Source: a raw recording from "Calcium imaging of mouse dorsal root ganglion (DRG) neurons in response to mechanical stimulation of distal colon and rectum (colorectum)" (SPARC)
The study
The authors image dorsal root ganglia (DRG) of mice ex vivo, still connected to the colorectum, to characterise how colorectal sensory neurons respond to mechanical and chemical (acidic hypertonic, inflammatory) stimuli and where in the ganglia these neurons lie. The recordings cover many ganglia and animals.

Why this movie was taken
It is one routine recording of many, not chosen for what it shows. It films the L1 ganglion of mouse 20200611 (male, 20 weeks, zymosan group; the record does not explain the group). VGLUT2 sensory neurons express GCaMP6f (brighter when calcium rises); widefield. The stimulus, read from the file name, is probably graded distension of the colorectum (15 to 60 mmHg); onset times are not recorded. Only a small share of a ganglion's neurons serve the colon. Top: fluorescence as deposited, reduced in size. Bottom: same field, aligned, each spot's rise over baseline relative to its surroundings (black none, white 4%), lightly smoothed in space and time; it hides whole-field changes, and focus shifts, movement or debris can light it up. Rings or crescents there are probably dust. 175 frames, 0 to 34.8 s, one in 12 kept, so brief events can be missed. Scale not recorded; the record's frame rate does not fit this file.

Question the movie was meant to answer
Do any neurons in this ganglion change calcium during the recording, and if so where and when?

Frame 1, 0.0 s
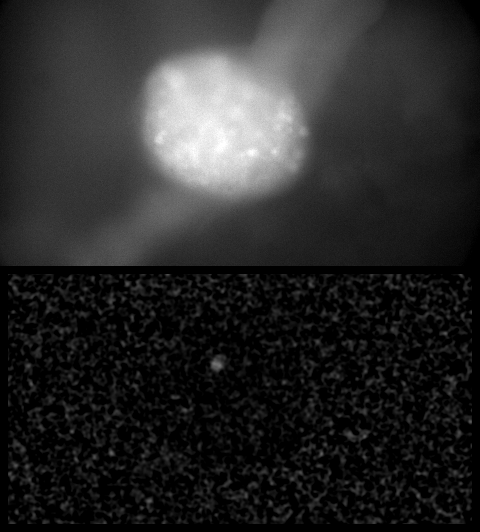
The L1 ganglion is a capsule packed with sensory neuron cell bodies, and the pale bands leaving its opposite sides are probably the spinal nerve and dorsal root. Each neuron is pseudounipolar: one stem axon splits into a branch to the periphery and a branch to the spinal cord. Distension of the colorectum would stretch the endings of mechanosensitive afferents, and their spikes would travel past the ganglion. Spikes that invade a soma open voltage-gated calcium channels, so GCaMP6f reports firing as a fast rise and slower decay. In mice, L1 colon afferents run mainly in the lumbar splanchnic nerves and are few, so most somata should stay silent even if distension works.

At this moment nearly the whole ganglion is quiet. Its strong, patchy fluorescence reflects resting indicator, somata overlapping in depth and perhaps autofluorescence, so bright cells are not necessarily active ones. One compact, soma-sized spot in the upper central ganglion already stands modestly above its baseline. This is probably one neuron with raised calcium, either spontaneously active or recovering from earlier firing; a single frame cannot exclude a focus shift, nor tie it to distension. A fainter patch lies outside the ganglion, where no somata are expected, and is probably not neuronal.

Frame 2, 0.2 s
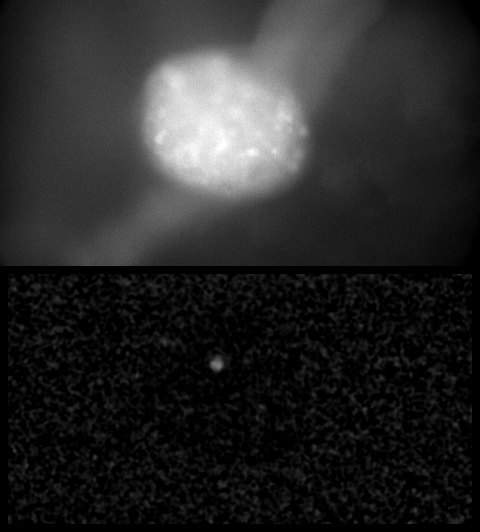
The same single neuron in the upper central ganglion still holds its calcium above baseline, and no other soma has clearly joined it. Its signal keeps its place and soma-like size and is about as strong as before or slightly stronger, while the flicker around it has dropped. That favours a real, local calcium elevation over noise, though smoothing in time partly links neighbouring frames and a small focus shift remains possible.

A signal that lasts 0.2 s says little about firing: GCaMP6f typically decays over several tenths of a second or longer in somata, so the cell could be spiking now or still clearing calcium from spikes before the recording began. The slight strengthening is too small to choose between these.

The faint patch outside the ganglion has gone, which supports reading it as non-neuronal. The other neurons remain at rest, with no sign of a distension-evoked group response.

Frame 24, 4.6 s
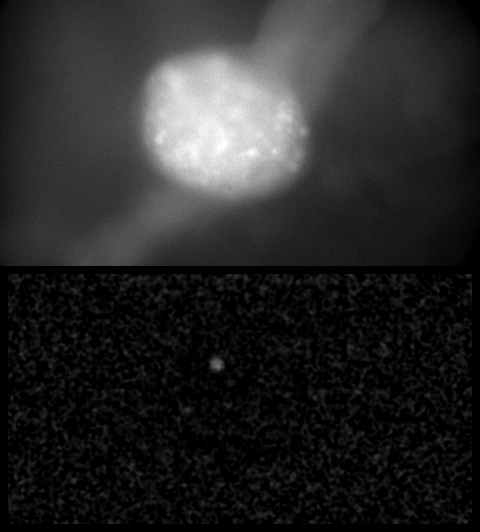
The one active neuron in the upper central ganglion keeps its calcium raised throughout these 4.6 s. Its signal is present at every sampled time, in the same place and at nearly the same strength, perhaps slightly weaker now. Recovery from a brief burst before the recording looks less likely, because GCaMP6f should have faded visibly by now. The cell is probably either firing repeatedly, so that calcium entry balances removal, or slowly clearing a large earlier load. In isolated DRG neurons, mitochondria take up such loads and release them slowly, holding calcium on a plateau. A stable focus offset relative to the baseline could look the same; a later fall or stepwise change would help decide.

The rise is only a few percent at most, but out-of-focus light from neighbouring somata dilutes it. No other neuron shows a lasting rise, so nothing yet indicates a distension response.

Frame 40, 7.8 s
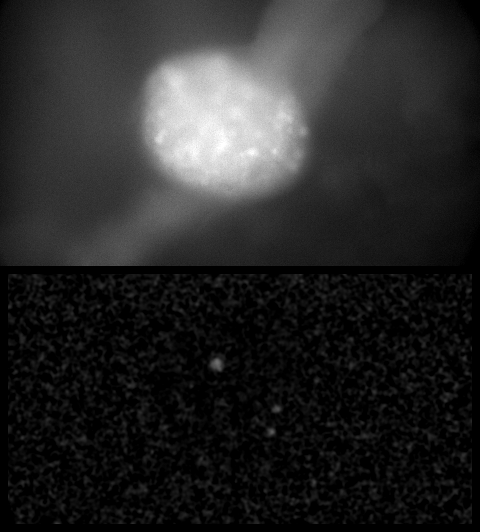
Two more neurons probably raise their calcium at the end of this interval. They lie close to each other in the ganglion half opposite the first cell, were indistinguishable from background at 7.2 s, and stand out by 7.8 s as compact spots, weaker than the first. A rise within about 0.6 s fits calcium entry during spikes. Near-simultaneous onset suggests a shared drive, and the start of a distension step is one candidate, but no stimulus time is known and two cells could coincide by chance. Electrical coupling of DRG somata, reported after inflammation or injury, mainly joins adjacent cells, and these two appear separated. A brief focus shift beside bright somata could mimic this, although the ganglion shows no obvious movement; persistence followed by decay would favour firing.

The first neuron stays elevated with no clear step as they appear, so its activity probably has a separate, ongoing cause. Most other somata remain quiet, as expected for sparse colon afferents.

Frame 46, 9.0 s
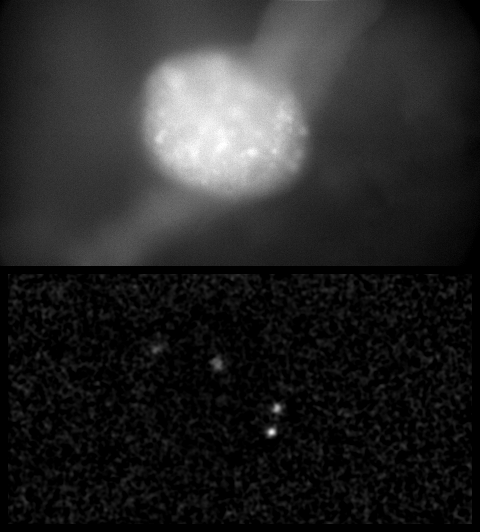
The two neurons in the half of the ganglion opposite the first cell keep accumulating calcium, so they are probably firing trains of spikes. Both climb quickly from 7.8 to about 8.4 s; one then roughly levels off, while the one farther from the first cell keeps rising and now exceeds it. A single spike's GCaMP6f signal should have peaked and begun to fade within this 1.2 s, so calcium from successive spikes is probably summing. Sustained firing would suit a slowly adapting afferent during held distension, but without a stimulus time that remains a guess. The growth in place, while other bright somata stay unchanged, weakens the focus-shift explanation.

A fainter, less compact signal emerges at 8.8 to 9.0 s near the ganglion's margin, on the first cell's side. It may be a deeper neuron recruited later, perhaps with a higher threshold, but slight movement of the edge could mimic it. The first neuron stays raised, with no clear response.

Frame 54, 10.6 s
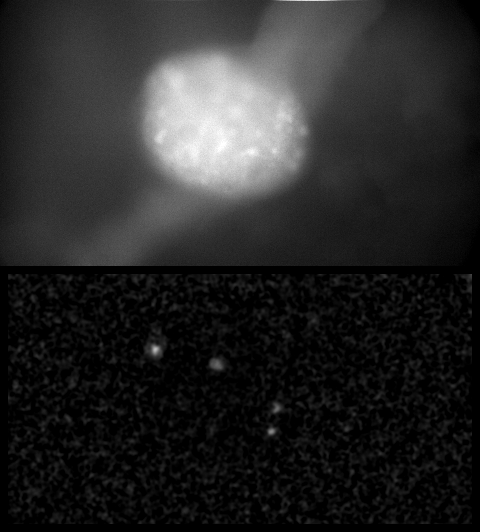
The two paired neurons have probably stopped or sharply slowed firing, while the neuron near the ganglion's margin becomes strongly active. The pair stays high until about 10.0 s, then both have lost about half of their signal by 10.6 s, a pace that fits GCaMP6f decay as calcium is pumped out and buffered. Rising and falling together strengthens the case for a shared input lasting roughly 2 s, perhaps a brief mechanical event at the colorectum, though no stimulus time confirms it.

The marginal neuron was already active during the later part of the pair's bout. Its signal dips by roughly a third near 9.8 s without vanishing, then climbs as a compact core with a faint halo, probably one soma whose light scatters through tissue. One uneven train of spikes, or two bouts run together, would do this. Opposite changes on opposite sides could in principle come from a slight tilt, but the ganglion moves by far less than a soma's width, and the changes stay confined to single somata, so separate neuronal activity is more likely. The first neuron stays raised and is fading only slowly.

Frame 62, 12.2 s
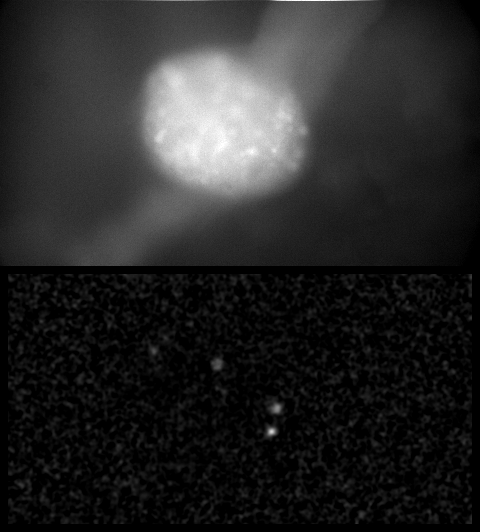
The paired neurons begin a second bout of firing together, about 4 s after the first began, as the marginal neuron falls quiet. Both members of the pair still hold roughly a third of their signal at 11.4 s, so calcium had not been fully cleared when entry resumed. They climb again between 11.6 and 12.2 s, the one farther from the first cell again the stronger. Two joint bouts make chance coincidence unlikely and favour a shared input or coupling. One held distension step would not by itself predict this on-off pattern; rhythmic contraction of the gut wall could, but that is a guess.

The marginal neuron peaks near 11.0 to 11.2 s and has lost about two thirds of its signal by 12.0 s, as expected if firing stops and calcium is cleared. It is strongest in the pair's pause, but it began during their first bout, so the alternation is loose. Endings loaded at different phases of one movement, or simply independent firing, would both fit. The first neuron stays raised but is fading slowly, with no step as either of the others starts or stops.

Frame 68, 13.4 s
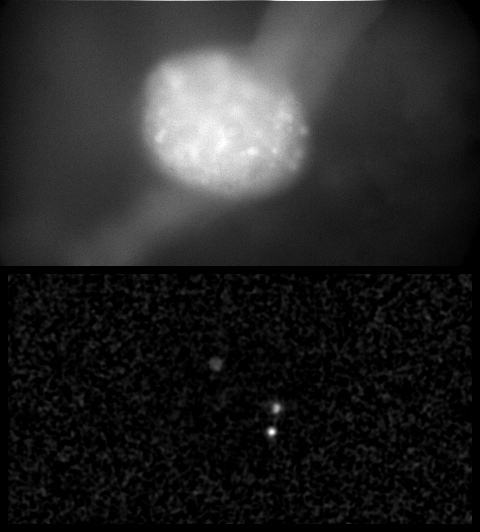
The paired neurons reach the peak of their second bout together, near 13.0 s, and have begun to lose calcium by 13.4 s. Both climb steeply until about 12.8 s, so calcium entry from repeated spikes outruns removal until then. Afterwards both dim by 10 to 15%, with no detectable lag between them. The brightest part of the cell farther from the first neuron reaches the top of the display range, which makes its peak look flatter than it is. A rise and fall this closely shared gives no sign of separate thresholds or adaptation, and fits one common input or electrical coupling.

The second bout is 10 to 20% larger than the first in both cells, partly because it starts on leftover calcium, so the pair shows no obvious fatigue or desensitisation after a pause of about 1.5 s. The marginal neuron's residual signal is gone by about 12.6 s, and it is silent at the pair's second peak. The first neuron has faded to clearly below its early level, in a slow slide unrelated to the pair's bouts, and no further soma is recruited.

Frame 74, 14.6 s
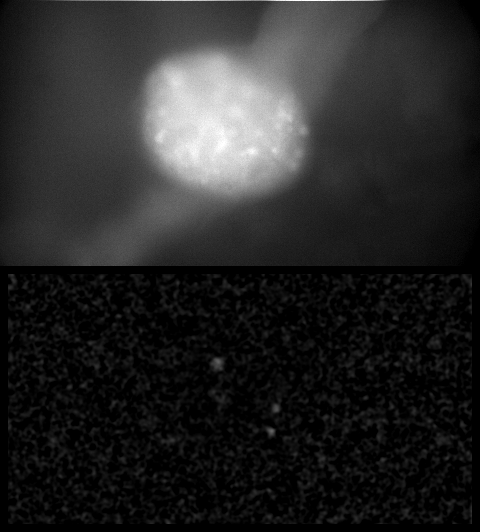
The paired neurons have probably ended or sharply cut back their second bout, and their somata are now clearing calcium. Both fade without a renewed rise and pass half of their peak near 14.2 s, as expected when entry drops and pumps and buffers take over. The cell farther from the first neuron, the stronger at the peak, ends about level with its partner. The early fall is about as fast as the one after 10 s, and half-recovery takes only slightly longer, about 1.2 s against 0.8 to 1.0 s. That suits a similar stop in firing with a somewhat larger load to clear.

The marginal neuron does not return as the pair fades, unlike before. That weakens both strict alternation and a simple rocking of the ganglion, and leaves these signals more likely neuronal. The first neuron keeps sliding down and has lost a third or more of its early signal; its decline neither pauses nor speeds up with the pair, so it is apparently independent. No new soma clearly joins.

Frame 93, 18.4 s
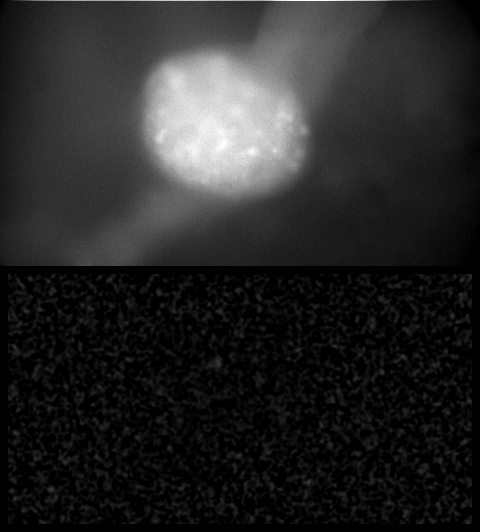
The ganglion is settling: the paired neurons finish most of their calcium clearance, and the first neuron continues a slow decline. The pair is faint by 15.2 s. The cell farther from the first neuron is close to background by about 17 s, while its partner keeps a small tail until about 18 to 19 s, so the two somata probably differ in calcium load or in how fast they extrude it. If the roughly 4 s spacing of their bouts reflected a regular gut rhythm, a third bout would have begun near 16 s. None appears; a slight bump in the farther cell alone near 16.3 s is close to noise and at most a stray spike. A steady rhythm is therefore less likely, though irregular contractions or a stimulus that has ended remain possible.

The first neuron has been fading at a nearly constant rate since about 7 s, without a visible step, and by 18.4 s less than half of its early signal remains. This argues against a fixed focus offset, but not against slow focus drift. An almost straight decline suggests firing that slowly dwindles, or calcium leaking out of a store at a steady rate, rather than simple clearance after one burst. The marginal neuron stays silent and no other soma joins.

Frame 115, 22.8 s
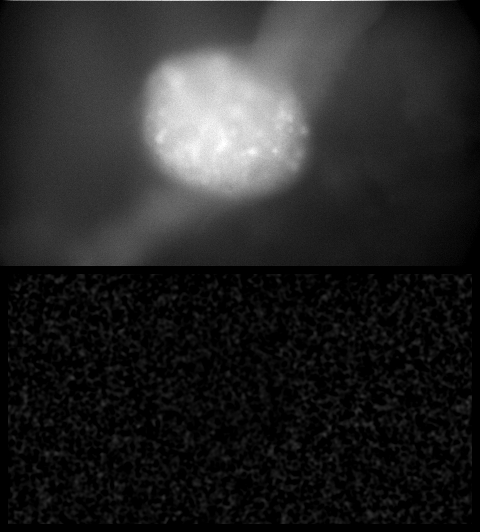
The ganglion is almost at rest, with the first neuron the only soma still shedding a long-lasting calcium elevation. Its signal stays just detectable until about 21 to 22 s, and its fluorescence relative to its surroundings is still falling at 22.8 s at nearly the same slow rate, about 0.15% per second. It has therefore not reached a floor, and its merging with the background is not yet full recovery. There is no new burst. Firing that dwindles over many seconds, or slow release from a store, would fit; slow focus drift relative to the baseline remains possible.

The paired neurons and the marginal neuron stay silent. Bouts like the earlier ones, lasting about 2 s, should have been caught here, although isolated spikes could be missed. A regular 4 s rhythm would also have brought the pair back near 20 s, so such a rhythm now looks unlikely. Either the input that drove these cells has stopped, or it is too weak to reach their threshold. If the colorectum is being distended during this interval, no visible soma reports it, but without stimulus times that cannot be tested.

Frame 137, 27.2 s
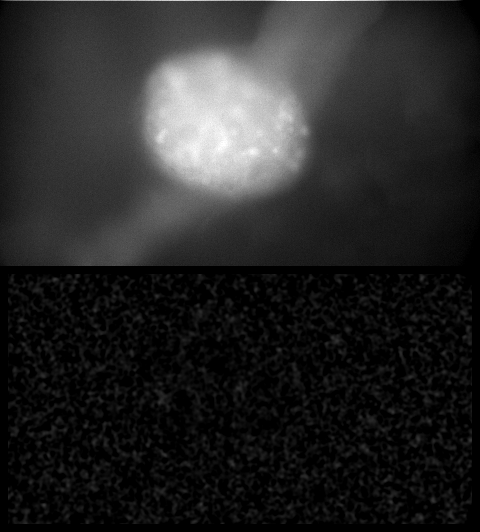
The marginal neuron fires again, briefly, in an otherwise quiet ganglion. Its soma, in exactly the place that was active near 11 s, brightens within about 0.4 s, peaks near 23.4 s at roughly a third of its earlier strength, and is essentially clear by 24.2 s. A fast rise and rapid loss at a compact soma fit one or a few spikes. In ganglia prepared this way, GCaMP6f can resolve single action potentials (PMC6513768). The return to the same spot makes noise or edge movement unlikely and shows that this neuron's path from ending to soma still works.

The paired neurons stay silent, roughly 8 to 10 s after their calcium cleared, several times the gap between their two bouts. The input behind those bouts has probably stopped or fallen below threshold; the endings could also have become less responsive. The marginal neuron fires without them, so its drive is at least partly separate. The first neuron's slow decline goes on beneath visibility. The weak patches at 27.2 s lie both inside and outside the ganglion, so they are no evidence of firing. Without stimulus times, none of this shows whether distension had ended.

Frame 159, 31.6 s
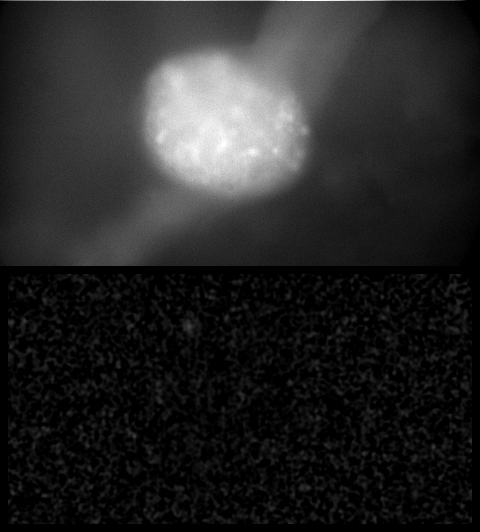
A fifth neuron, near the ganglion's upper margin, probably fires weakly. It lies about a quarter of the ganglion's width from the marginal neuron, so it is a different cell. Its soma gives a slight, uncertain flash near 29.6 to 29.8 s, then a clearer rise to about 31.0 s, and is already weaker at 31.6 s. A fast rise and slower fall fit a few spikes admitting calcium, followed by clearance. The signal is only about a quarter of the paired neurons' bouts and nearly twice as broad as the other active somata, so the cell probably lies deep and out of focus, and its true calcium change may be larger than it looks.

The pair and the marginal neuron stay silent, so any shared input has not returned to them, and the first neuron is near the end of its slow decline. A very faint flicker recurs beside a bright soma at another edge of the ganglion. Slight movement could produce this; it is less likely for the new signal, a single rounded spot that comes and goes while the rim around it does not change.

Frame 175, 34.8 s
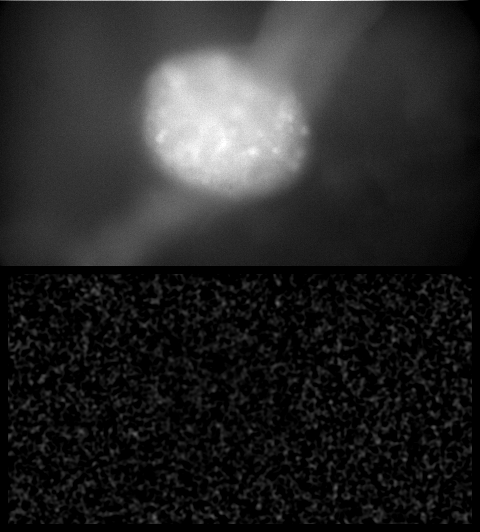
The deep neuron near the upper margin finishes its weak burst, and the ganglion ends the recording at rest. Its signal is essentially lost in background by about 32.4 s and does not clearly return, as expected when a few spikes stop and a small calcium load is cleared. The paired neurons and the marginal neuron stay silent, no new soma shows a lasting rise, and the first neuron's slow decline has nearly run its course. The stronger flicker at 34.8 s covers the whole field, including areas without neurons, so it is noise, probably because smoothing has fewer frames at the end.

Over the whole recording, about five somata probably changed calcium: one fading slowly from an early plateau, two with joint bouts near 8 to 10 s and 12 to 14 s, one near the margin firing around 9 to 12 s and briefly at 23.4 s, and one deep cell near 31 s. Such sparse activity fits a few colon afferents in L1, but spontaneous firing remains possible; without stimulus times, none can be assigned to distension.

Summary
The L1 ganglion houses pseudounipolar sensory neurons. Spikes from their peripheral endings can invade the soma and admit calcium, which GCaMP6f reports. Here nearly all somata stayed at rest, and about five probably changed calcium. One upper central neuron was already raised at 0 s, held a plateau for about 7 s, then faded at a nearly constant rate until the end. Two nearby neurons in the opposite half rose together from about 7.6 s and fell from about 10 s to roughly a third by 11.4 s. They rose again from about 11.6 s, peaked together near 13 s and cleared by about 17 to 19 s; these bouts probably reflect spike trains. A neuron near the margin began at 8.8 s, peaked near 11 s in the pair's pause, and flashed again briefly at 23.4 s. A different, probably deep neuron near the upper margin responded weakly near 31 s. The record's frame rate does not fit this file, so durations and kinetic arguments are provisional.

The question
Answered for whether, where and when; not for why. Some neurons very probably changed calcium. The clearest are the paired neurons, absent at 0.0 s, present at 7.8 s, strong at 13.4 s and gone at 22.8 s, with rises of 4 to 5% over their surroundings. They are also active together in three other recordings of this ganglion, so they are real, excitable cells. The marginal neuron is also secure: it is compact, active twice in the same place, and probably active again in another recording. The upper central neuron's excess of about 4% is absent in a shear recording of the same field, so it was probably a real elevation, though its rise was never seen and focus drift could contribute. The deep neuron near 31 s is least certain; faint signals recur at its place in the shear recording. Smoothing and frame skipping could hide brief or weak responses. Without stimulus times, the movie cannot show whether distension caused any of this.

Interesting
1. The paired neurons fired two bouts with no measurable lag, though they lie more than two soma widths apart. A similar double-peaked joint bout occurs in a shear recording of this ganglion, so graded distension steps are not needed to produce it. Muscular-mucosal afferents answer both stimuli (PMC6513768), but that class is described only in the pelvic pathway (PMC6288476), not in the splanchnic one that serves L1. A shared gut contraction is therefore one candidate; electrical coupling is another, as colitis raises the share of coupled DRG neurons from 0.7 to 12.1% (PMC4602093). I am confident of the joint timing, not of the cause. Recording pressure and gut movement alongside full-rate imaging, then blocking gap junctions or cutting the splanchnic nerve, would separate these.

2. The upper central neuron held a plateau and then declined almost in a straight line for over 20 s, independent of the pair. It could be firing at a dwindling rate, perhaps sensitised after zymosan, or releasing calcium slowly from mitochondria. My confidence is moderate for the calcium change and low for the mechanism. Nerve block with tetrodotoxin or lidocaine, a mitochondrial calcium-exchanger blocker and focus-controlled imaging would test this.

3. The marginal neuron was strongest in the pair's pause, but it began during their first bout, did not return after the second, and fired alone at 23.4 s. Its input is therefore probably separate rather than the opposite phase of one movement. My confidence in the firing is good, and in the separate input moderate. Repeated distensions with logged onset times would show whether it and the pair have different thresholds.

